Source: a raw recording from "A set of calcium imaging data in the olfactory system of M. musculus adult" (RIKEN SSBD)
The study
Two-photon GCaMP imaging in living adult mice, at several levels of the olfactory system, compares activity during nasal airflow (natural breathing, artificial sniffing or continuous flow) and during odors at several dilutions.

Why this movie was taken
It is a blank trial (no odor, inferred from the file name) in a concentration series with butyric acid and 'Hex' (hexanoic acid or hexanal). The mouse is tracheotomized, with artificial sniffing at one cycle per 0.6 s (inferred). GCaMP3 (brighter when calcium rises) is imaged in mitral/tufted cells of the olfactory bulb, inferred to be their dendrites in glomeruli. Both panels show the same 509 x 24 µm strip, 0.66 µm per pixel, enlarged 3x. Top: gray fluorescence, lightly smoothed. Bottom: dF/F against the mean of 48-53 s, blurred by 4 µm: black no change, red +30%, yellow +80%, white +150% or more, blue -25%, cyan -50%. There are 207 frames, 0.106 s apart, each the mean of 3 scans, from 48.0 to 69.8 s of a 73 s recording. Stimulus and sniff times are not recorded; odor onset in the odor trials is inferred at about 55 s. No motion or bleaching correction; detector offset not subtracted.

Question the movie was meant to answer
Without odor, does the calcium signal change during artificial sniffing, and if so when and where along the strip?

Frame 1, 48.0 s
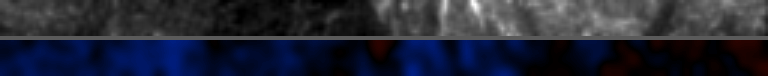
The strip cuts across the input layer of the olfactory bulb, where mitral and tufted cells spread dendritic tufts inside glomeruli. Each glomerulus collects axons from sensory neurons sharing one odorant receptor, and their glutamate depolarizes the tufts. Calcium then enters through voltage-gated channels and NMDA receptors, and GCaMP3 brightens. Periglomerular and short-axon cells shape this drive by inhibition. Many olfactory sensory neurons also respond to the pressure of airflow, so in other work sniffing clean air alone can pace the bulb. This blank trial asks whether artificial sniffs, about 0.6 s apart, do so here; with roughly six frames per cycle, GCaMP3's slow decay should blur but not necessarily erase such a rhythm.

At this moment the dendrites look quiet. One half of the strip holds bright, fibrous processes, probably dense labelled dendrites of one or more glomeruli; a dark gap separates them from dimmer, finely textured neuropil. The dim neuropil and the nearest bright fibres sit modestly below their own 48-53 s average, while the far bright neuropil is near or slightly above it. The low areas may be in a trough between bouts of activity, but one frame cannot separate that from noise or slight movement.

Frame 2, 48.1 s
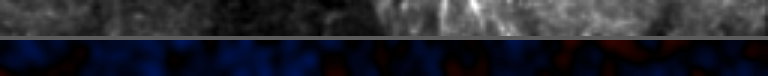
The dendrites are regaining calcium signal across much of the strip, though none is strongly active. Averaged over each territory, the dim neuropil and the nearest bright fibres, which were 6-9% below their own mean a tenth of a second ago, are now only 1-4% below it. The far bright neuropil hardly differs from its mean.

The dim picture looks patchy because few photons reach each small area, but the territories as wholes moved the same way by 4-6 points, more than averaged photon noise should produce. A slight, shared return like this could be the start of a weak airflow-driven calcium rise, since tufts in one glomerulus share their sensory axons and GCaMP3 can brighten over about 0.1 s. It could also come from a small shift in focus. One step cannot decide between them; recurrence at about 0.6 s would point to sniff-locked drive.

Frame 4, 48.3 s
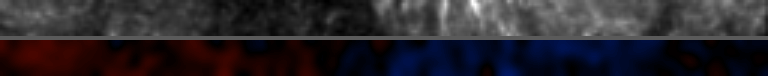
The dim neuropil's calcium signal has climbed from 6-9% below its mean at 48.0 s to 3-6% above it. Its two halves differ in timing: the part next to the sparse gap was already at its high level by 48.2 s, while the part farthest from the bright fibres is still rising. The sparsely labelled gap brightened more weakly. A weak airflow-driven volley, in which shared sensory axons depolarize many tufts together, would fit this coherent rise over about 0.3 s.

The bright dendrites have started down. The fibres rose with the dim neuropil to their mean at 48.2 s and then lost about 5% in 0.1 s, and the tufts near the dark cleft fell at the same time. Glomeruli can follow sniffs at different phases, and lateral inhibition might also contribute, but neither is shown here. The fibres keep their positions, so sideways movement is not the cause; a focus change could still produce opposite changes. Recurrence at 0.6 s remains the test. In a tracheotomized mouse breathing bypasses the nose, so breathing motion need not share the sniff rhythm.

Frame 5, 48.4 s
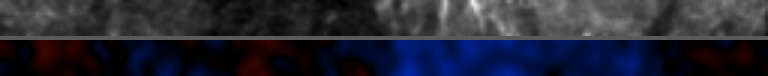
The dendrites in the bright neuropil are losing calcium signal together. The cleft-side tufts and fibrous dendrites now form one nearly continuous low stretch, about 7% below their mean near the cleft and 11% below in the fibres. It ends near the sparsely labelled gap on one side and a darker cleft on the other, and the neuropil beyond that cleft stays slightly above baseline. Such borders suit one glomerulus, or a few neighbours, whose tufts share input. Probably calcium is being cleared between bouts of excitation, with the 48-53 s mean including the peaks; periglomerular inhibition could add to the fall. The fibres hold their positions while dimming.

The dim neuropil is falling too, but in sequence: the half next to the gap has dropped just below its mean, while the far half has lost only part of its rise. A fall of about 5% in 0.1 s is within reach of GCaMP3, which released calcium with a half-time near 0.13 s at 37 °C in vitro (PMC4630588). An ordered decline fits the end of a weak volley better than noise does; a slight focus change remains possible.

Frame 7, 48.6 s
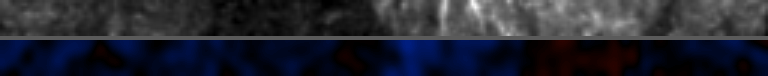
The tufts in the part of the bright neuropil next to the dark cleft are gaining calcium together. Over about 0.2 s they climbed from 7% below their mean to slightly above it. The fibrous dendrites beside them reached their lowest level, about 13% below, at 48.5 s and only then began to recover. The stretch that dimmed as one therefore separates into at least two domains, so it is less likely to be a single glomerulus than I allowed.

A steady rise filling one compact territory is what shared sensory input would produce, and its speed is plausible for GCaMP3. It is probably a weak volley, perhaps driven by airflow, reaching one glomerulus earlier than its neighbour.

The dim neuropil follows the fibres: the half next to the gap hit its trough at 48.5 s and is coming back, while the far half is still falling. The tissue beyond the cleft moves the other way, dropping about 3% below its mean as the others recover. Local focus change is still possible; a repeat about 0.6 s later would favour sniff drive.

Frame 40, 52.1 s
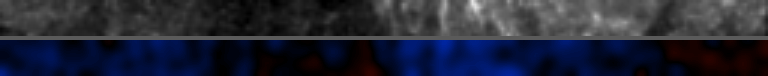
The mitral and tufted dendrites are following a small, repeating calcium rhythm without any odor, with a period of 0.60 s, that of the artificial sniff. In the latest cycle, roughly 51.5 to 52.1 s, the tufts beside the dark cleft peaked first, at 51.6-51.7 s. The fibrous dendrites and dim neuropil peaked at 51.8-51.9 s, the far dim half slightly last. The cleft-side tufts then fell first, the fibres next and the dim neuropil last. Over the cycles so far the cleft-side tufts lead the fibres by only about 0.07 s. Tissue beyond the cleft runs nearly opposite, ending slightly above its mean while most of the strip sits in a trough.

The same order fits the events at 48.3-48.6 s, six periods earlier. Airflow-sensitive sensory axons probably drive each glomerulus at its own phase, perhaps sharpened by inhibition. From trough to peak the fibres change by about 10-16% and the other territories mostly by 5-12%, with no lasting shift in level. The strip barely moves sideways with the rhythm, by less than 0.04 µm; a sniff-locked focus change could still contribute.

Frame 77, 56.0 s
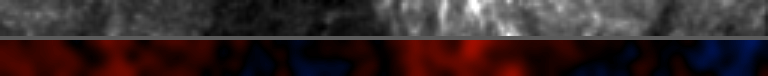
The mitral and tufted dendrites are still being driven rhythmically in clean air, and around 55 s, when odor would probably begin in the other trials, some territories pass through a brief bout of stronger cycles. The cleft-side tufts reached about 15% above their mean in two successive cycles, at 54.7 and 55.3 s, without fully returning to it in between, and the outer dim neuropil reached about 11% at 55.4 s. By 55.8 s both were back at their usual level. With no odor given, this is spontaneous waxing of the drive or of bulb excitability; butyric acid in this series lifts the fibres and the inner dim neuropil by 70% or more for about 6 s.

In the last cycle to 56.0 s the usual order held: the cleft-side tufts recovered first and were already falling as the fibrous dendrites and dim neuropil peaked, while tissue beyond the cleft ran roughly opposite. Stable phases are expected if sensory axons with different airflow sensitivity or latency feed different glomeruli.

A thin process in the sparse gap brightened at 54.9-55.5 s and faded by 55.7 s. It stayed up for about a whole sniff cycle, so this looks like its own slower calcium event rather than the sniff rhythm.

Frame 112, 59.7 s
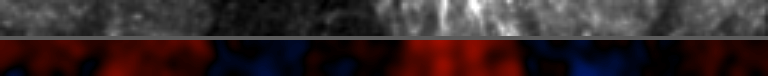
The inner dim neuropil, next to the sparse gap, has entered a stronger state while the rhythm continues. From about 57.8 s its cycles rose as a whole, from peaks of about 6% to 11-17% above its mean, and their troughs no longer fall clearly below it. The outer part did not follow: its peaks stay near 5-7%, it still dips below its mean, and it lags slightly. The two parts are probably separate glomeruli, so treating the dim neuropil as one unit was too coarse.

Each bright territory also waxes on its own schedule. The fibrous dendrites reached about 18% at 57.8 s, dropped to 9% below their mean at 58.6 s, and rose again to about 17% at 59.6 s. The cleft-side tufts had two strong cycles at 58.3-59.0 s, then weakened. Changes confined to single territories fit varying sensory drive or local inhibition better than one focus drift across the strip. Nearly 5 s after the presumed odor time, no response of odor size has appeared.

The usual order holds, with tissue beyond the cleft highest at 59.2-59.3 s as the others fall. The thin gap process brightened again from 58.6 to 59.2 s, outlasting a full sniff cycle, so it does not follow the sniffs.

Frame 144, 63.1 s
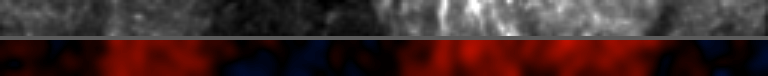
The mitral and tufted dendrites remain locked to the 0.60 s rhythm in clean air, still without a sustained odor-sized response some 8 s after the presumed odor time. Tissue beyond the cleft peaked at 62.8-62.9 s, while the fibrous dendrites and outer dim neuropil were near their trough. The cleft-side tufts rose sharply at 63.0 s, and the fibres and inner dim neuropil reached their high level at 63.1 s. Tissue beyond the cleft is therefore roughly opposite to the fibres and about 0.2-0.3 s, nearly half a cycle, ahead of the cleft-side tufts. Staggered sensory input could give this sequence without requiring inhibition between neighbours.

The territories traded strength over this interval. The fibres kept strong cycles until 61.4 s and then weakened; the cleft-side tufts were weak at 60-60.6 s and strong again from 61.8 s, now reaching about 14%. The inner dim neuropil stays raised: its peaks are still 9-14% and its troughs only brush its mean or dip a few percent below, as at 62.9 s. Tonic input, larger volleys or a slow focus change could each hold it there. The sparse gap shows little rhythm.

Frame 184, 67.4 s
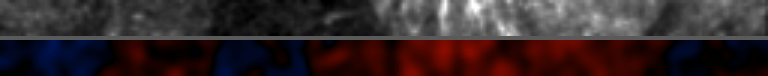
The inner dim neuropil has lost its raised state, although its tufts still follow the airflow rhythm. It held peaks of about 13% until 64.4 s and then fell within one or two cycles; by 66.2 s even its peaks were about 4% below its mean. Its swing per cycle shrank only modestly, from about 12% to 8-9%, so mainly the level dropped. Since 66.7 s it has partly recovered, reaching about 3%. The outer part sank more slowly from about 64 s and stays below its mean, still cycling.

So drive or excitability probably fell in these two territories, or local inhibition rose. The fibres, meanwhile, kept cycling around their mean and reached 13% at 66.7 s and 10% at 67.4 s, which makes one tilt or focus drift along the strip a less complete explanation, though it is not excluded. In the latest cycle tissue beyond the cleft rose at 66.9-67.0 s, the cleft-side tufts recovered by 67.2-67.3 s, and the fibres peaked at 67.4 s, the familiar order some 12 s after the presumed odor time.

The sparse gap brightened by about 5-8% at 65.4-65.8 s, and its thin process brightened again at 67.4-67.5 s; both look like separate slow events.

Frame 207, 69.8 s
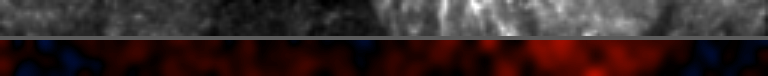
The mitral and tufted dendrites end the blank trial still following the 0.60 s rhythm, with no sustained odor-sized response almost 15 s after the presumed odor time. The main change in this interval is a dip in the fibrous dendrites: they fell about 14% below their mean at 68.3 s and 11% below at 68.9 s, barely reaching it in between, then rose to about 7% at 69.2 s. The outer dim neuropil was also low, averaging 6-9% below its mean over the cycles and deepest at 68.3 s, and came back to its mean only in the last frame. The cleft-side tufts did not share this loss, which points to reduced drive or added inhibition in particular territories, with local focus change as the alternative.

In the last cycle the cleft-side tufts fell first, by 69.3 s, the fibres at 69.4 s and the inner dim neuropil at 69.5 s. Tissue beyond the cleft peaked at 69.4-69.5 s, the cleft-side tufts rose to about 12% from 69.6 s, and the fibres and inner dim neuropil passed baseline by 69.8 s. This order fits airflow-sensitive sensory axons driving neighbouring glomeruli at different phases. The sparse gap drifted about 3-5% above its mean, with its thin process quiet.

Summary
In the olfactory bulb, sensory axons drive mitral and tufted cell dendrites inside glomeruli, and GCaMP3 reports the resulting calcium. In this blank trial the dendrites followed a steady rhythm of 0.60 s, the presumed sniff period, from 48.0 to 69.8 s. Neighbouring territories kept fixed phases: on average the cleft-side tufts led the fibrous dendrites by about 0.08 s, the inner and outer dim neuropil followed them by about 0.02 and 0.05 s, and tissue beyond the cleft ran nearly opposite. Strength varied over seconds and separately by territory: the cleft-side tufts waxed near 55, 59 and 62-64 s, the inner dim neuropil from 57.8 to 64.4 s, and the fibres peaked at 57.8 s and dipped at 68-69 s. Airflow-sensitive sensory axons probably paced the tufts; in rats, stopping nasal airflow abolished the bulb's slow rhythm (PMC3027679).

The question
Largely answered. Without odor, the signal changes at the artificial sniff period throughout, usually by 5-16% from trough to peak averaged over a territory, with extremes about 18% above and 14% below the mean. The rhythm is clear in the fibrous dendrites, cleft-side tufts, both parts of the dim neuropil and tissue beyond the cleft, and weak (about 1% either way) in the sparse gap. The inner dim neuropil and fibres have sharp borders matching the regions butyric acid excites in the odor trials, and the same order appears before odor in the three odor trials compared, which supports glomerular activity. No sustained response follows 55 s, against 70% or more for about 6 s with butyric acid. The rhythm-locked sideways shift is under 0.04 µm, and the falls are compatible with GCaMP3's decay (PMC4630588). Focus changes are not excluded without a calcium-insensitive label, and locking to airflow is inferred from the period.

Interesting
1. Neighbouring territories keep a repeatable order. Their sensory axons may differ in airflow sensitivity or latency, local inhibition may shape timing, or the mix of mitral and tufted dendrites may differ. The order is sure, its cause is not. Record airflow and a red calcium-insensitive label, then vary flow and block inhibition locally.

2. Territories wax and wane independently over seconds, most clearly the inner dim neuropil, whose whole cycle was raised at 57.8-64.4 s and then fell below its mean. Sensory drive, periglomerular inhibition or excitability may vary by glomerulus; a single focus drift fits poorly, local focus change is possible. The variation is clear, its origin unsure. Repeat blanks with focus tracking and simultaneous imaging of sensory axons.

3. A thin process in the sparse gap brightened at 54.9-55.5, 58.6-59.2 and 67.4-67.5 s. The first two events lasted about a whole sniff cycle and came while the cleft-side tufts were strong, so it may be a dendrite sharing their bouts, or it may have moved through focus. Low confidence. Fast volumetric imaging would trace it.

